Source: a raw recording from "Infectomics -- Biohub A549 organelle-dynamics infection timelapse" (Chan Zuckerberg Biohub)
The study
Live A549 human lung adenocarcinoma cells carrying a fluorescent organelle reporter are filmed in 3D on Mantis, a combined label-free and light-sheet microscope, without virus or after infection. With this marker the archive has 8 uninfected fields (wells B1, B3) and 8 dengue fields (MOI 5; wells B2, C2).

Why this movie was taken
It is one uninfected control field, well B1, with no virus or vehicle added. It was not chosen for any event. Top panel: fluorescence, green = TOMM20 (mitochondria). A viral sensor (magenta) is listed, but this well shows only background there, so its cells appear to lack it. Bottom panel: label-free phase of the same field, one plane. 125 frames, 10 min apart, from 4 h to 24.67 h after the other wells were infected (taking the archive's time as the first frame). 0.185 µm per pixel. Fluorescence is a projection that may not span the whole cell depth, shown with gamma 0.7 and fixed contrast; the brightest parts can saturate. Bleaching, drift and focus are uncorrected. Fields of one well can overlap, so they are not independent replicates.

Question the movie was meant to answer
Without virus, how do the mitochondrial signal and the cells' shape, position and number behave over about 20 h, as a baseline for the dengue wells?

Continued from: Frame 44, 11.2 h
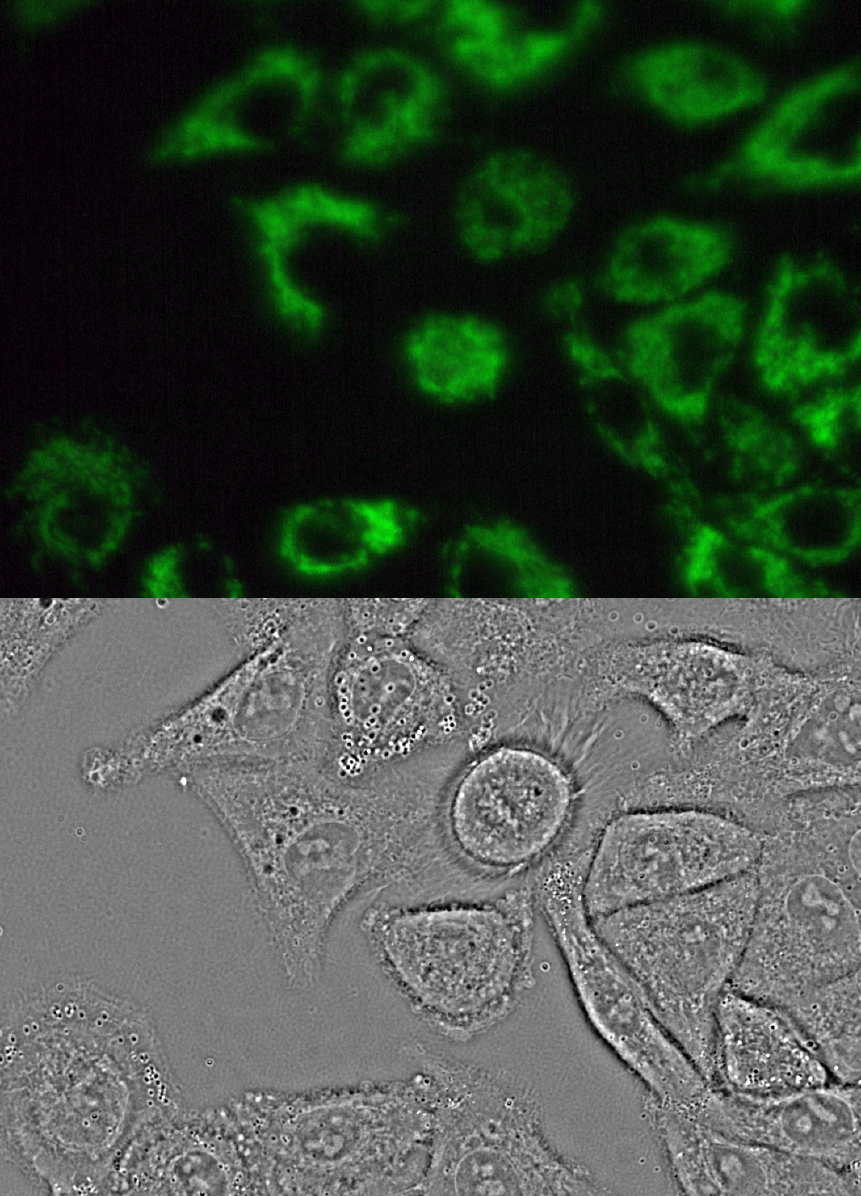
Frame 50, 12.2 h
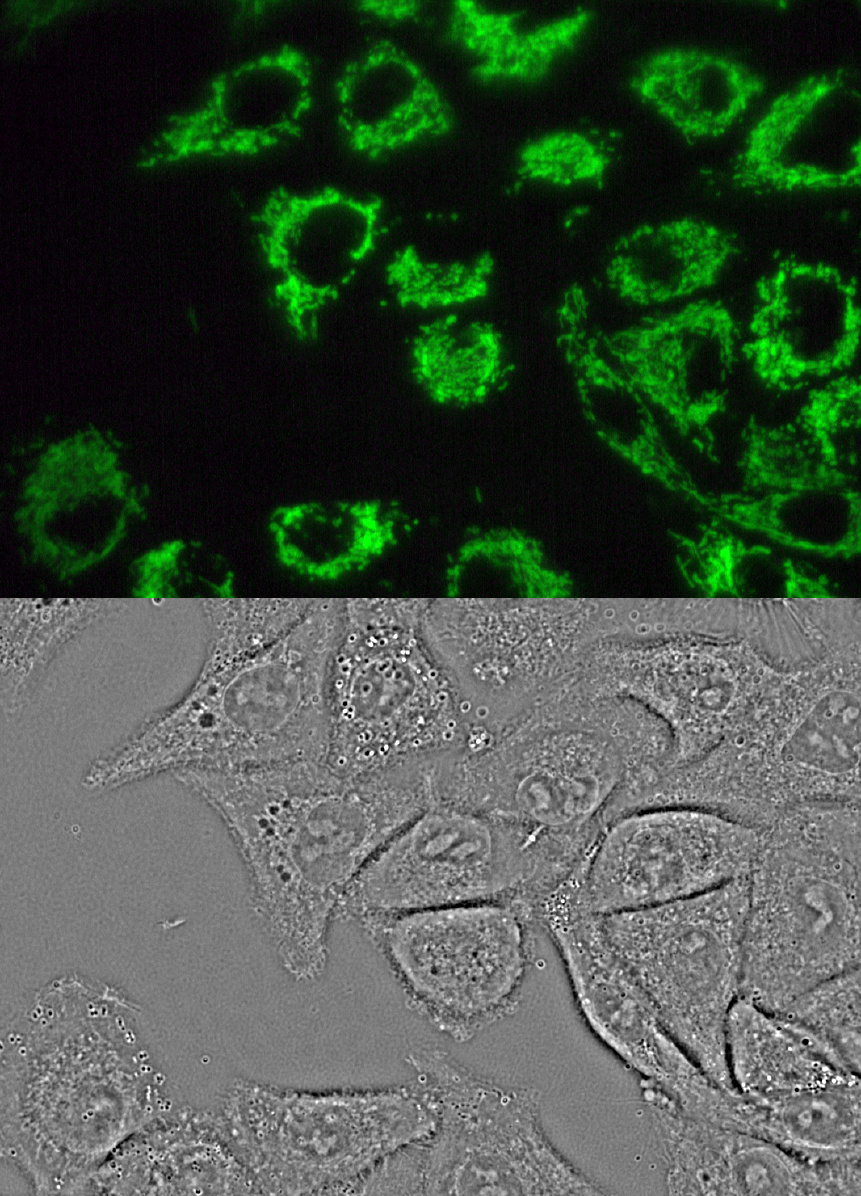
The central cell completes division, and its daughters return quickly to interphase shape. A furrow and polar blebs appear by 11.3 h, about 20 minutes after rounding, with a chromatin bar in the upper half and short mitochondria in both; by 11.5 h there are two cells. The upper daughter is already flat then, while the lower stays thick until about 11.7 h. By 12.2 h both have nuclei with bar-like nucleoli, fitting rapid nuclear and nucleolar rebuilding. A dense rod with short arms, probably the midbody in its bridge, lies between them from 11.7 h and is still present at 12.2 h, so abscission has not finished.

Mitochondria largely ring or cup the nuclei at 11.7 h, then by 12.2 h gather on the side of each nucleus away from the sister, leaving a few behind. This mirror symmetry probably reflects dynein-driven transport toward centrosomes left at the old spindle poles, though neither is labelled.

Among the earlier division's daughters, the upper one loses its ruffle and tapers, while the lower one's mitochondrial crescent closes around its nucleus. At the upper-right margin a flat cell has withdrawn by 12.2 h, leaving taut fibres like those of mitotic cells; its body is out of view. Threads are sharp again across the field at 11.3 h, confirming defocus at 11.2 h.

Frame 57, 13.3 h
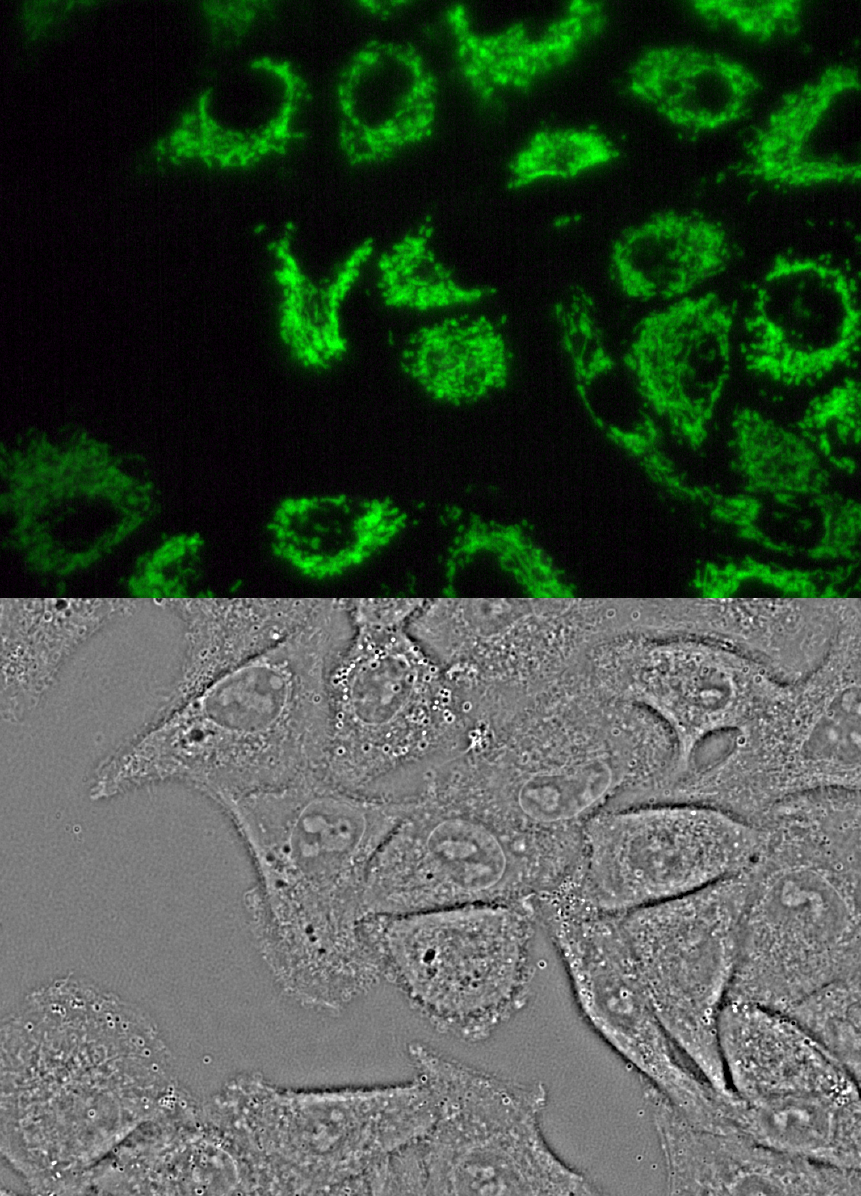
The lower daughter of the upper-left division rebuilds a front toward open substrate and reorganises its mitochondria to match. A ruffle curls from its tapered end at 12.7 h, then spreads into a broad lamella by 13.3 h. As the ruffle forms, the mitochondrial ring opens on the far side of the nucleus. Its contents gather into a V-shaped wedge between nucleus and lamella, with two arms hugging the nucleus. Repositioning along microtubules, perhaps with nuclear movement, is likely. Here the organelles follow within about 20 to 40 minutes, less lag than before.

The central division's daughters separate: the midbody's arms shorten until 12.8 h, and by 13.0 h only a compact dense dot remains, so abscission probably comes about 1.5 h after cleavage. Both still keep nearly all mitochondria on the sides facing away from each other; the lower one's cluster swings toward its outer corner but does not surround the nucleus, so the mirror symmetry outlasts the bridge.

At the upper-right margin the withdrawn cell re-enters by 12.5 h with a short dense rod beside it, so a division outside the field is likely, though unseen. The thick cell beneath the central daughters gains dark vacuoles by 13.0 h without dividing. The vesicle-rich cell narrows, and the lower-left cell broadens its lamella.

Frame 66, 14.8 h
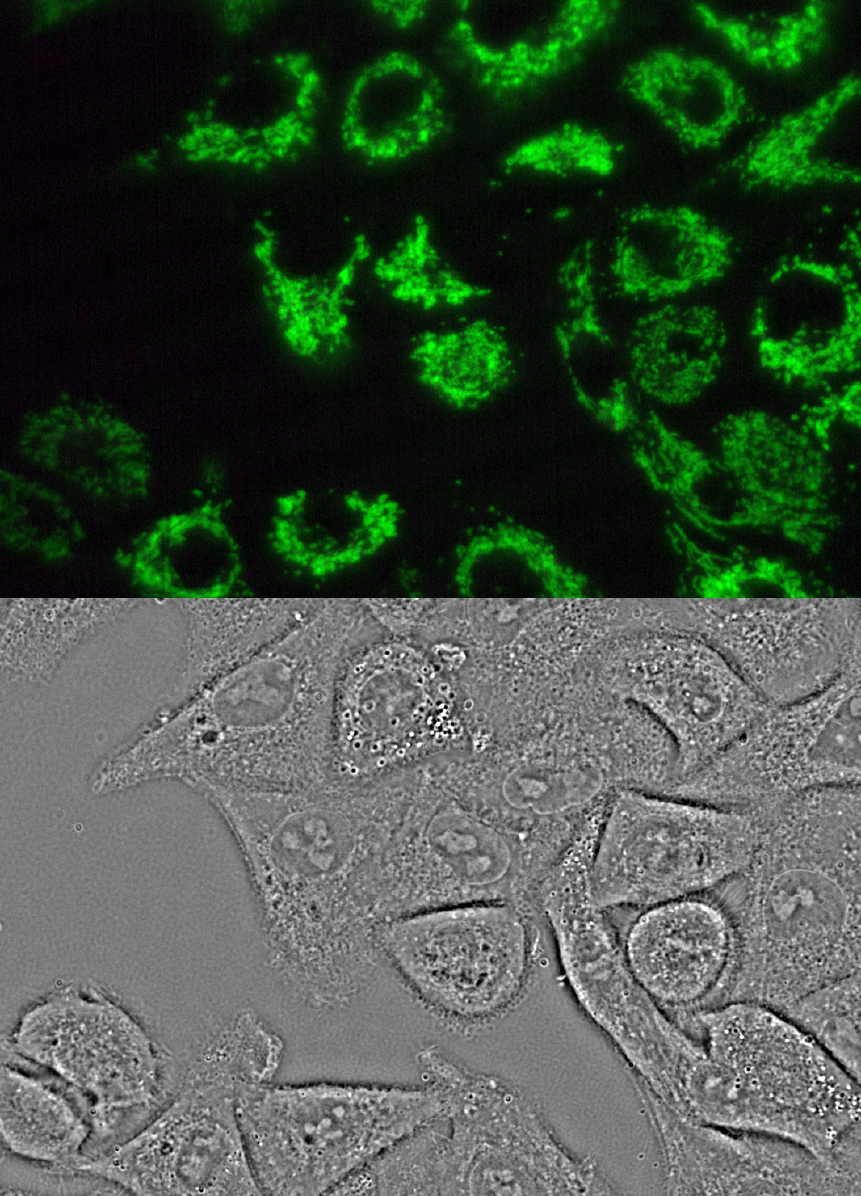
Two more cells enter mitosis, and one finishes cleavage. The lower-left cell is still spread at 14.3 h, is a sphere on retraction fibres by 14.5 h, and is two closely apposed daughters at 14.8 h. Both carry TOMM20 signal as dim as their parent's, so division passes on a low reporter level as well as the organelles.

In the right-hand group, the triangular cell keeps a threaded network until 14.3 h. By 14.7 h its mitochondria are scattered dots although the cell is still angular, and only at 14.8 h is it round, with patches lacking mitochondria where chromosomes or spindle probably lie. Neighbours keep threads, so this supports mitotic fission and shows that fragmentation is not simply a result of rounding.

Surrounding cells keep moving. The slender cell beside it slides toward the central daughters, nucleus and mitochondria together, as its leading process lengthens; this is real translocation. A cell next to the lower-left division ruffles into vacated space. The thick cell beneath the central daughters becomes more compact and its large vacuoles become less conspicuous, without dividing.

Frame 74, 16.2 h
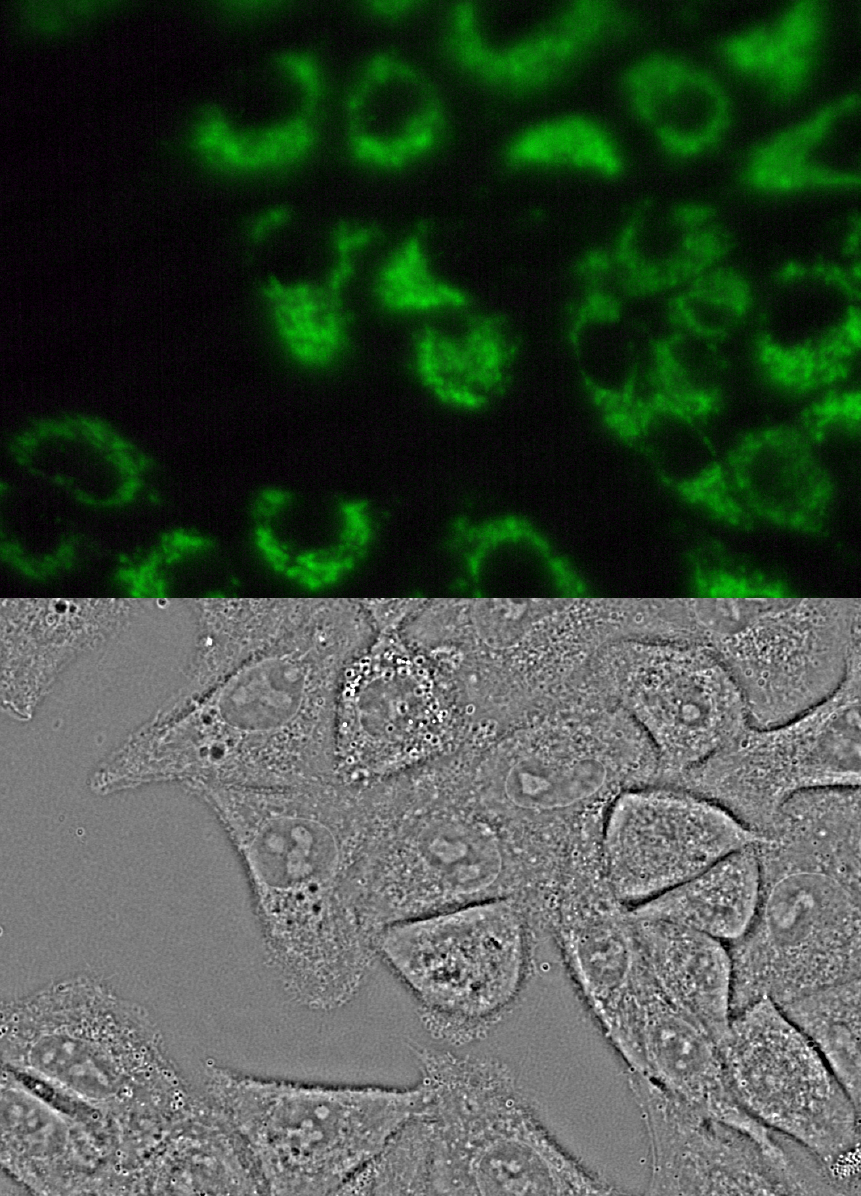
The right-hand cell completes mitosis, and its daughters rebuild interphase form in a crowded setting. By 15.0 h it has cleaved into two round cells with dot-like mitochondria. By 15.3 h both are angular and wedged between neighbours, and clear mitochondrial rings surround their nuclei by 15.5 h. Short threads then appear, again fitting post-mitotic fusion. The lower daughter flattens until its nucleus is visible, while the upper stays thicker, probably because neighbours limit its spreading. Neither shows the strong outer-side clustering of the central division, so that mirror symmetry is not a fixed outcome.

The dim lower-left daughters also spread, their mitochondria opening into threaded rings around nuclei with visible nucleoli.

The slender cell's leading process flattens, and mitochondria thin out there by 16.0 h, so its advance has slowed. Dark vacuoles gather below the nucleus of the upper-left division's lower daughter and become conspicuous again in the thick central cell; their contents are unknown.

The near-global TOMM20 blur at 16.2 h is defocus, not network collapse.

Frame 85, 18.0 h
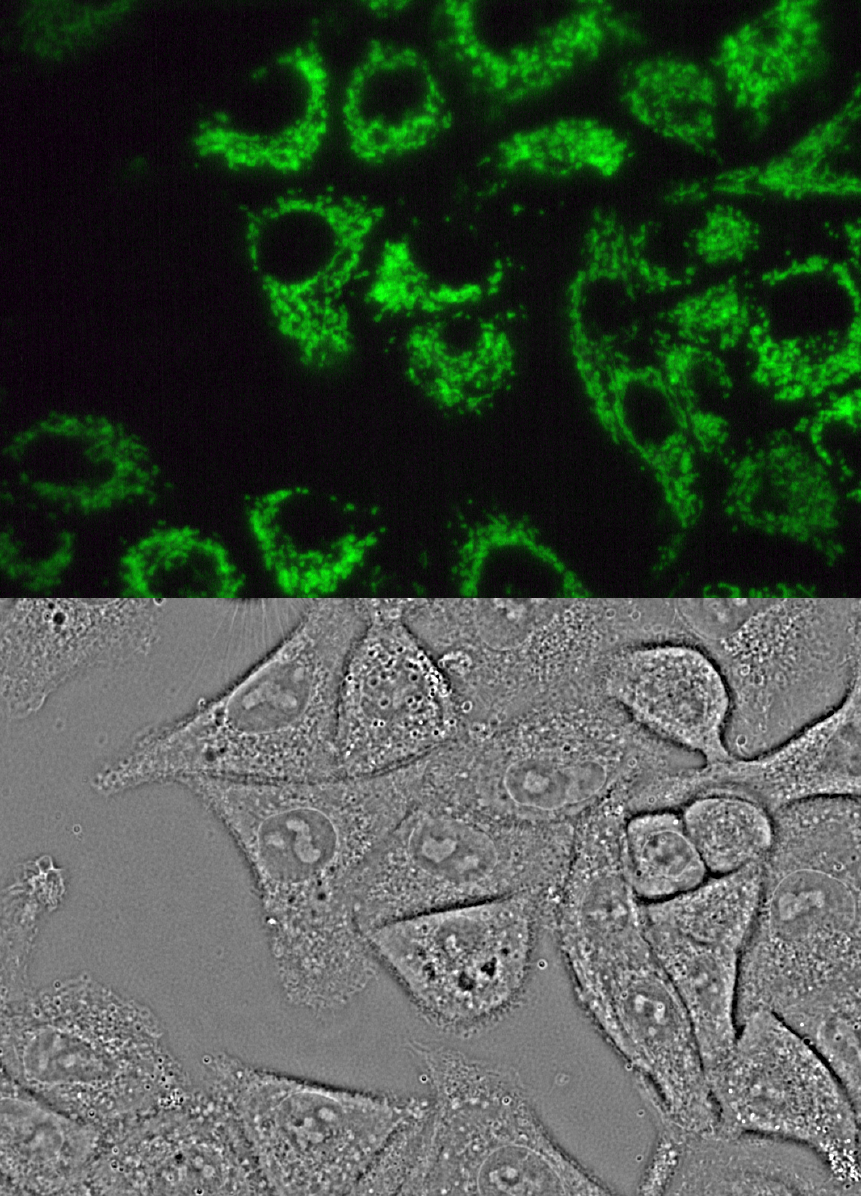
Another cell in the crowded right-hand group divides. The thick upper wedge, a neighbour that lay above the pair born at 15.0 h, is still spread with a mitochondrial ring at 16.0 h, is a sphere filled with short mitochondrial pieces by 16.3 h, and is two cells by 16.7 h, again about 20 minutes from rounding to cleavage. The new daughters stay compact over an hour after cleavage, though the left one shows a nucleus with nucleoli by 18.0 h. Nuclear rebuilding therefore does not wait for spreading, which neighbours probably restrict.

At the top margin, next to the upper-left division's upper daughter, a dimly labelled cell pulls in its edge at 17.7 h, leaving dense retraction fibres, and shows only a rounded rim at 17.8 h. This looks like mitotic rounding, with most of the cell out of view.

The slender cell keeps long threads along its side, and a strand enters its tapered end at 17.0 to 17.3 h. The upper-left division's lower daughter closes its mitochondrial ring around its nucleus.

The upper-right cell thickens onto a narrow stalk as mitochondria cover its nuclear region; given the earlier false alarm, contraction is as likely as mitotic entry. Vacuoles in the thick central cell enlarge, possibly by fusion. Sharp mitochondria from 16.3 h confirm defocus at 16.2 h.

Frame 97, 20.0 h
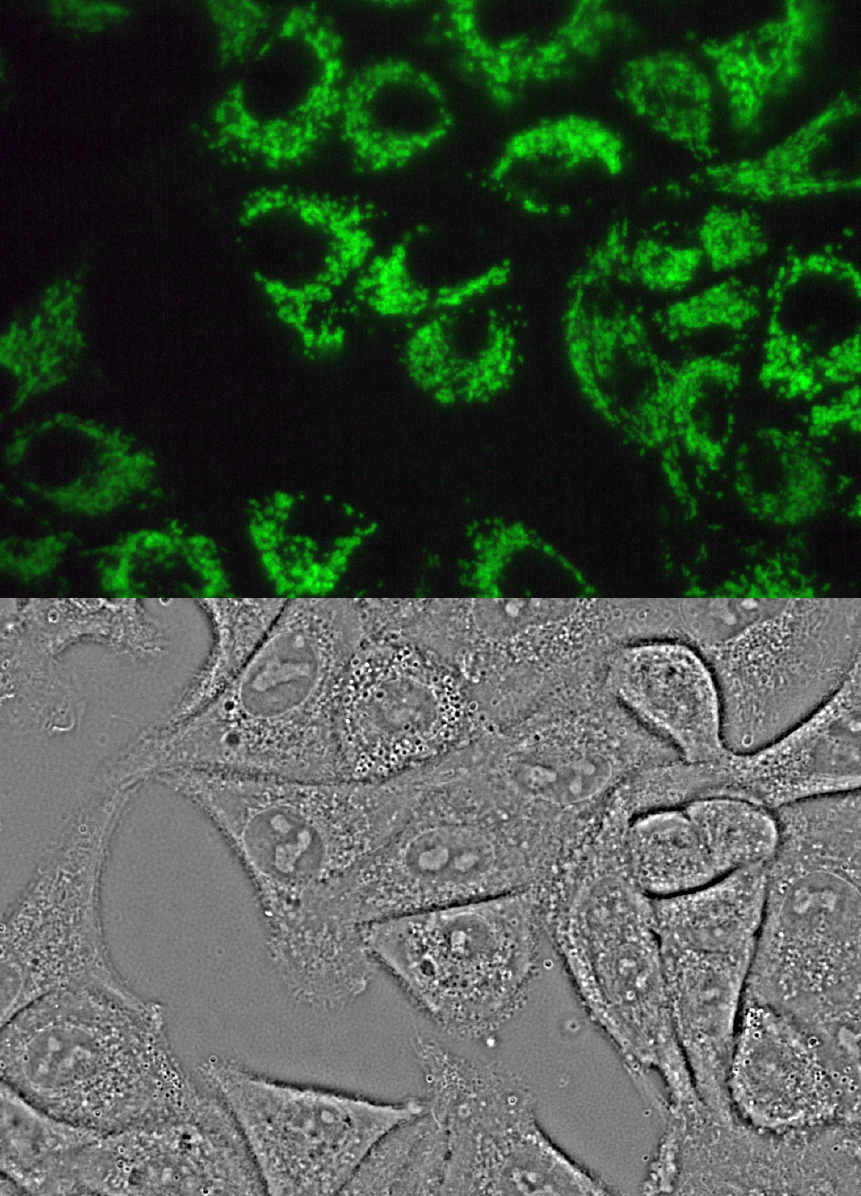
A cell from the left margin migrates into the open substrate and closes part of the gap. A ruffled process leads at 18.0 h, lengthens and meets the tapered end of the upper-left division's upper daughter by about 19.3 h. The cell body and dim mitochondria follow, again behind the edge, and by 20.0 h the contact is a continuous strip, perhaps an early adhesion.

At the top margin the rounded cell is still spherical at 18.2 h and re-spreads by 18.3 to 18.7 h. A second cell there then retracts at 18.7 h, is round at 18.8 to 19.2 h and flat by 19.5 h. Both are probably mitoses, judged from rounding on fibres and fast recovery, but no cleavage is seen inside the field.

The stalked upper-right cell stays undivided for two hours and shows nucleoli at 20.0 h, so its thickening was contraction, not mitotic entry. The crowded newborn pair flatten against each other until their boundary fades from 19.3 h. Their TOMM20 clusters remain separate and a notch persists, so close apposition or overlap is more likely than fusion.

In the central division's upper daughter, a thin string of mitochondria begins to pass round the nucleus on the side facing its sister, eight hours after cleavage. The vesicle-rich cell flattens, leaving vesicles ringing its nucleus. The lower-right cell contracts by 20.0 h but keeps a mitochondrial ring, so mitosis is unproven.

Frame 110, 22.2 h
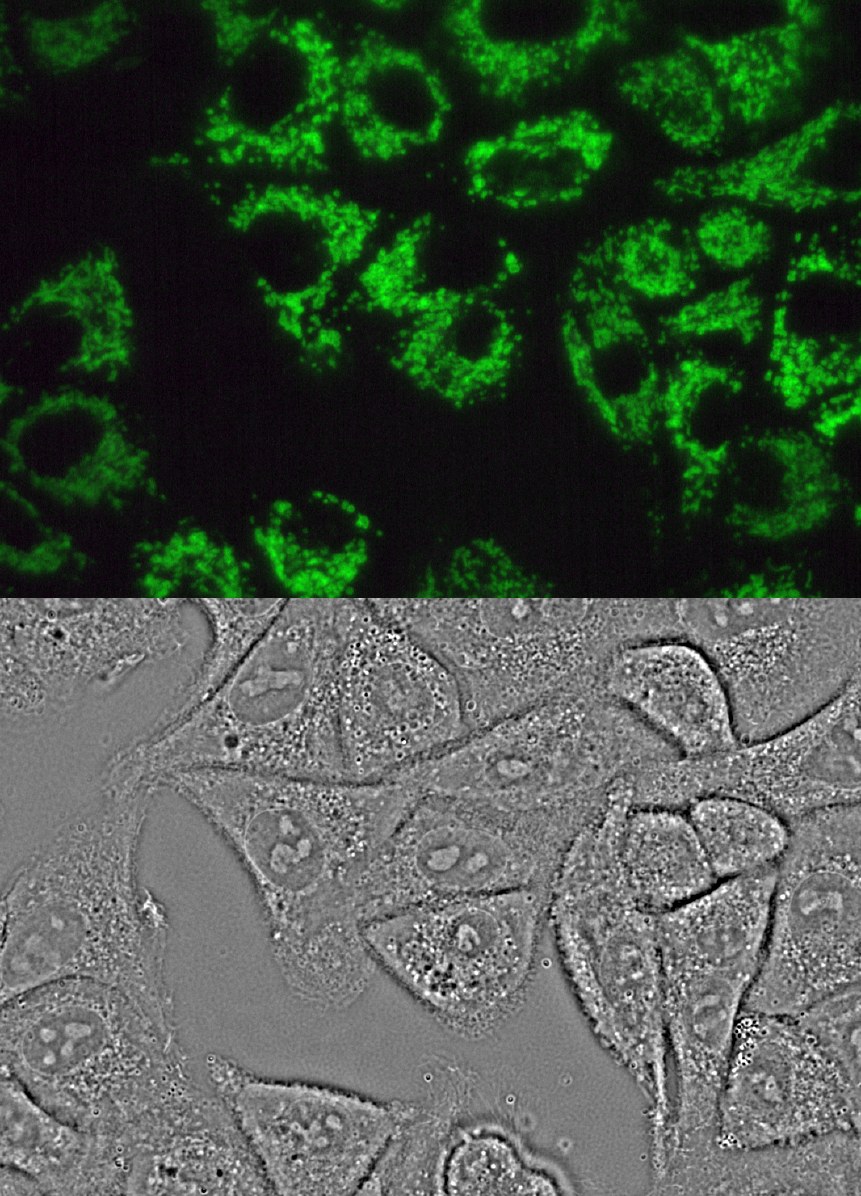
A cell at the lower edge divides, while earlier ambiguous contractions and contacts resolve. This cell is still spread at 21.5 h, round by 21.8 h, and by 22.2 h is indented and ringed by small blebs, with fibres left on the substrate. Its TOMM20 ring has become dim, scattered dots. The indentation is probably a cytokinetic furrow, but two separate daughters are not yet clear; the dimming may reflect its height above focus.

The crowded newborn pair regain a sharp boundary by 21.5 h, ruling against fusion. The lower-right cell blebs around 20.3 to 20.7 h, then flattens with a visible nucleus, so its contraction was not mitotic entry.

The migrating cell at the left margin brings its nucleus fully into the gap and ruffles along its free edge. Its threaded mitochondria form a crescent between nucleus and edge. In the upper daughter of the central division, the one-sided mitochondrial cap inherited at birth finally closes into a perinuclear ring by about 22.0 h, without division. Its sister keeps a crescent on its outer side, so the two daughters lose their mirror arrangement at different times, some ten hours or more after cleavage.

